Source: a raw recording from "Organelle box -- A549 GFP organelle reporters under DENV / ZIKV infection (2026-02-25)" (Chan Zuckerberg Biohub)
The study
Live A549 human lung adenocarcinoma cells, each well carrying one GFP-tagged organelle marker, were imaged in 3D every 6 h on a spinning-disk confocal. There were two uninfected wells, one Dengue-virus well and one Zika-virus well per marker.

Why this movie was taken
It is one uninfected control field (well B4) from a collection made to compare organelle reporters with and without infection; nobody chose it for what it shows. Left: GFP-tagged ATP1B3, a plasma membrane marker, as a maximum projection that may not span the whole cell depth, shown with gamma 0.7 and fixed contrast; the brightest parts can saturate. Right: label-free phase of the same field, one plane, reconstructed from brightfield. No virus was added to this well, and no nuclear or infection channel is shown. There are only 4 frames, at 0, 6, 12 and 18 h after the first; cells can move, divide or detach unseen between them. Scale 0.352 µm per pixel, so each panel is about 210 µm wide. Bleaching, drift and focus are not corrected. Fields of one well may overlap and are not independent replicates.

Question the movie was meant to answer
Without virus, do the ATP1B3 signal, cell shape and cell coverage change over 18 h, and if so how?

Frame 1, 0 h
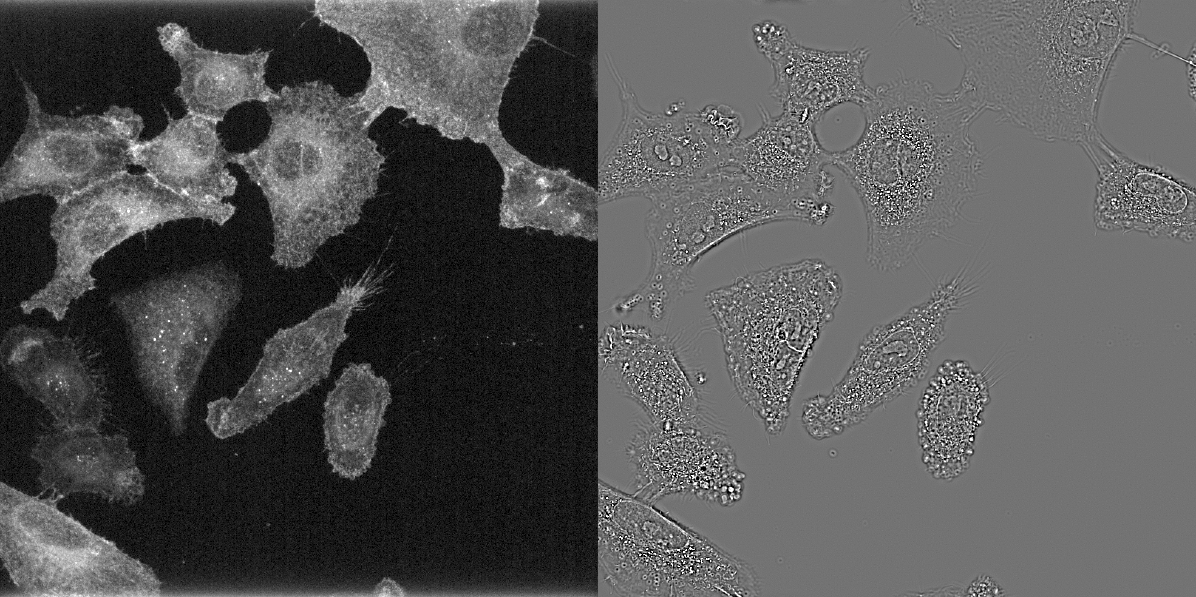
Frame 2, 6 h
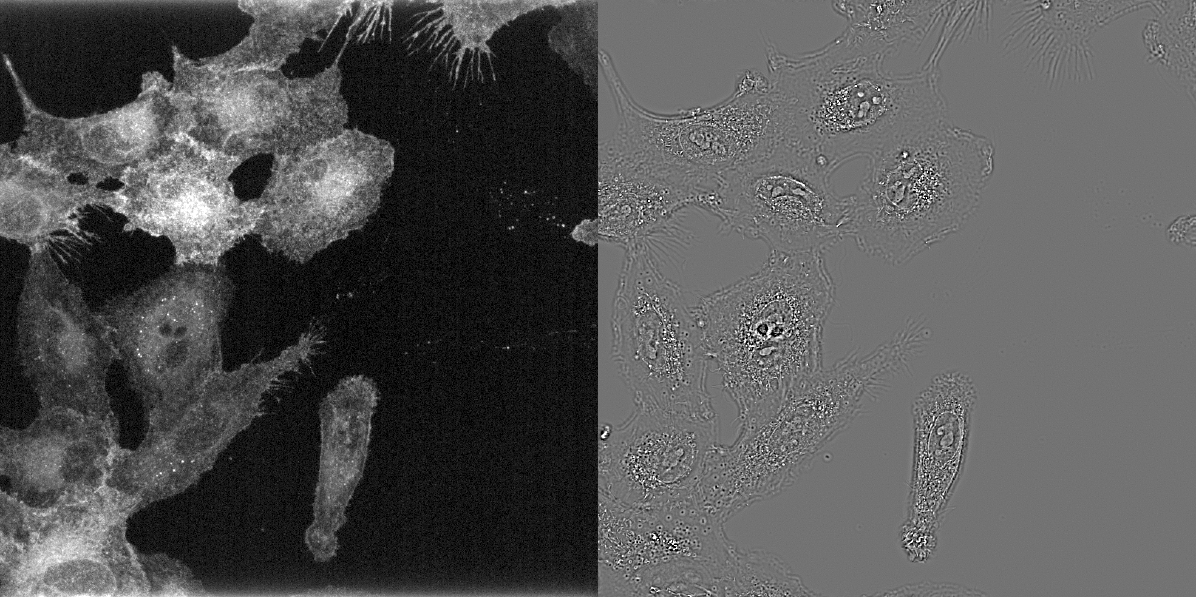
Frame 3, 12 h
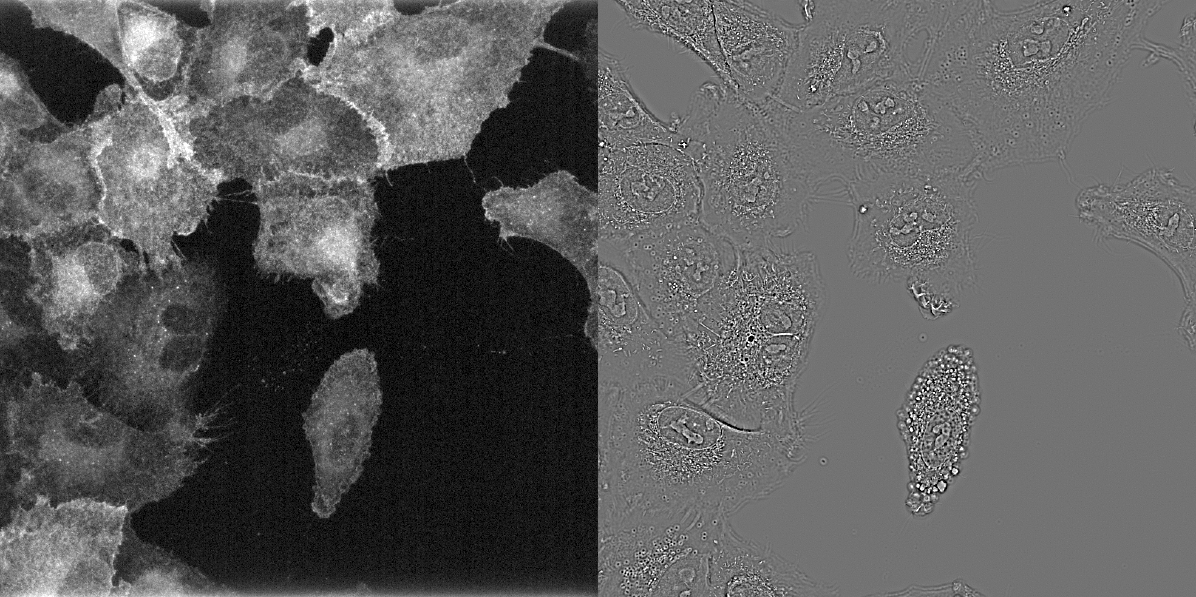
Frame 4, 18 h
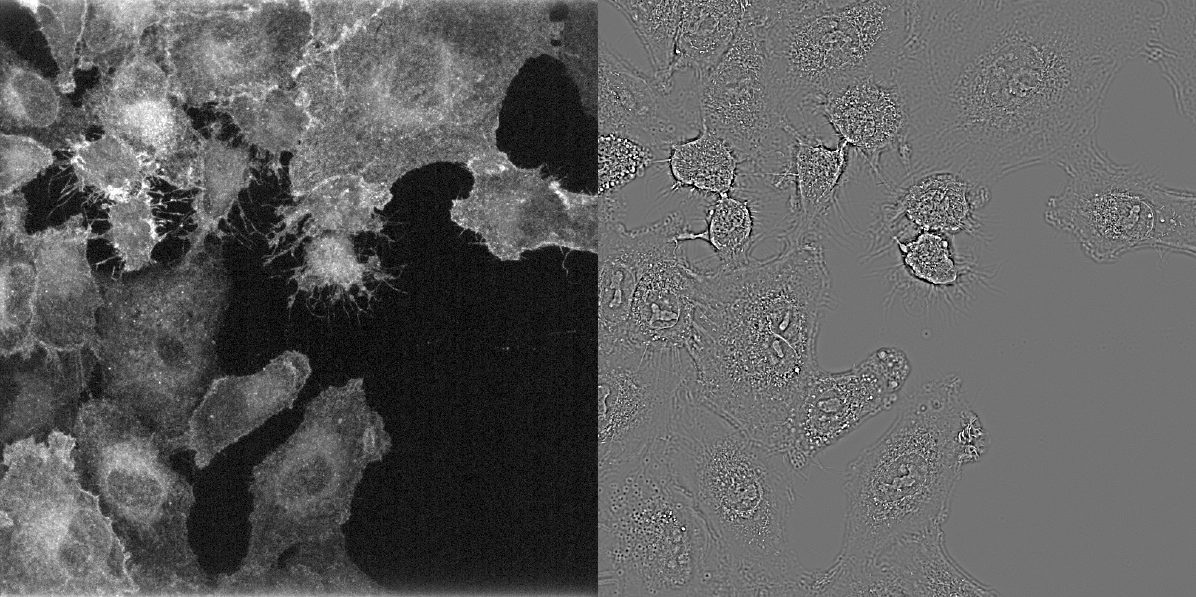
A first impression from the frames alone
Three neighbouring pairs of cells become compact in the same 6 h interval. The frames show broad cells with nucleoli at 12 h. At 18 h, three compact pairs with narrow waists occupy that ground, and another compact, high-contrast cell sits at the left field edge. Flat cells beside them stay flat. Known mitotic rounding and respreading would produce such pairs. Several together in one neighbourhood could mean related lineages, a locally shared cell-cycle cue such as fresh space and spreading after 6 h, or chance. A non-mitotic alternative is a local contraction passing between coupled neighbours. No division was caught, so synchrony is known only to within 6 h.

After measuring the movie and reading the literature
Three neighbouring cells probably divided within six hours
In 1 of 4 uninfected films of lung cancer cells, three pairs of small joined cells appear near each other in the last frame; they look like newly divided sisters, but no division was filmed, and chance or shared ancestry could explain finding three together.

What is missing comes first: no division was filmed, no chromosome marker exists, and with frames 6 h apart neither synchrony nor ancestry can be tested. A blinded count over all uninfected fields was not possible here.

The observation holds. In 1 of 4 uninfected fields, at 18 h, three of three claimed pairs are there, each two compact bodies joined by a narrow bridge and fringed by fine ATP1B3-positive fibres, where broad nucleolated cells lay at 12 h. Rough outlines give 456-567 um2 per pair against 1334-1692 um2 for candidate parents. The single-plane phase and the GFP projection agree, so projection did not create the pairs. Phase contrast is raised (46-56 against 24-40 in flat cells), but a vesicular cell at 12 h also gives 46, so contrast alone does not identify division. An automatic rim detector failed its positive control.

The shapes are best read as newly divided sisters. One comparable pair could be followed: in another field of the same well, a bridged, fibre-fringed pair at 0 h gives way to flat nucleolated cells with a straight shared border at 6 h. A dividing cell, and another bridged pair, occur in the second well. Cells in the upper left went from about 11 to about 15, where three divisions predict 14 and contraction 11; edge crossing makes this supportive only. One pair has a clear single parent, one a likely parent, one two candidates. The nearest opened paper describes fibres that persist through mitosis and guide respreading (PMC7614879). Rounding without mitosis can leave fibres too (PMC10165398, abstract), so I keep about 85% for all three.

Does the trio need a cause? With about 17 cells, a published 19 h A549 doubling and an assumed 1-2 h visibility, three pairs should occur in 2.5-13% of snapshots, and in at least one of 16 frames with probability 0.33-0.89. Rates bracketed from these movies are less generous, 0.02-0.18. Parents are as close as the tightest 4.6% or 18.4% of triples, depending on who produced pair A. So some excess is possible. Two adjacent mitotic events appear in 1 of 3 other uninfected fields, but the trio in none (0 of 12 frames).

Kinship may add to chance: related cells have correlated cycles and clonal colonies can divide in step. A cue from fresh space is known in dense sheets, untested here. The record has no paper. This is ordinary proliferation, correctly noticed; synchrony is unproven.

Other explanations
1. Local contraction between coupled neighbours, no mitosis (about 6%). For: neighbours compact together; interphase rounding can also leave retraction fibres (PMC10165398, abstract only); phase contrast does not separate it. Against: three twosomes each with a bridge, flat cells beside them unaffected, count about 11 to 15 and not 11, control pair respreading as flat nucleolated cells.
2. Shared lineage correlating division times (about 35% as contributor). For: a loose cluster at 0 h; relatives' cycles correlate in other cells (PMC7018508). Against or missing: no lineage traceable.
3. Local cue from fresh space or stretch (about 5-8%). For: moderate closeness of parents; dense MDCK responds to expansion (PMC7617330). Against: sparse field, effect weak at low density in that paper's Wee1 test, other edge cells did not divide; trio in 0 of 3 other fields.
4. Death or detachment (about 1%). Against: no fragmentation like the blebbed body in uninfected2_3 at 18 h.
5. Imaging or projection artefact (<1%). A maximum projection can overlay cells and exaggerate fibres or hide gaps, but the separate single-plane phase shows the same bodies, bridges and fringe. Single-plane phase can alter apparent areas and hide nucleoli, so sizes and nucleolus loss are weak. Six-hour sampling makes nearby events look simultaneous: this could create the apparent synchrony.

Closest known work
Nearest: PMC7614879 (opened at passages): same - retraction fibres persist through mitosis and daughters respread along them into the mother's footprint; differs - MCF10A, fast imaging, no clustering of divisions. Nothing new is left about the shapes; only the unproven clustering in A549.
PMC7018508 (opened at passages): cycle lengths correlate up to second cousins; reports no spatial trend; neuroblastoma and mouse ES cells.
PMC13473582 (opened at passages): clonal human bone marrow stromal colonies more synchronised than a non-interacting model; primary cells, traced founders.
PMC7617330 (opened at passages): expansion or stretch causes a burst of mitoses in dense MDCK.
PMC6039982 (opened at passages): A549 pedigrees, rounding before division, 19 h initial doubling; toxin-exposed.
PMC10165398 (abstract only): non-mitotic rounding resembles mitotic rounding, including fibres.

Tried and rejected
Phase-texture segmentation merged whole cell groups. A dark-rim detector run on all 24 frames failed its positive control: it did not isolate the six visible bodies or the control pair, so its blanks mean nothing; main 18 h had the most rim pixels of the 16 uninfected frames (421, next 291), but DENV and ZIKV frames reached 401-697 without a trio. Phase rms is not specific to compact pairs. Patch registration gave an unreliable 11-13 px shift. GFP level was not used: compact cells are thicker. Unequal daughter size (337/213, 274/182, 366/201 um2) was not pursued: one plane only. A dark-edged group at the bottom of uninfected1_1 at 6 h is cut by the edge and was not counted.

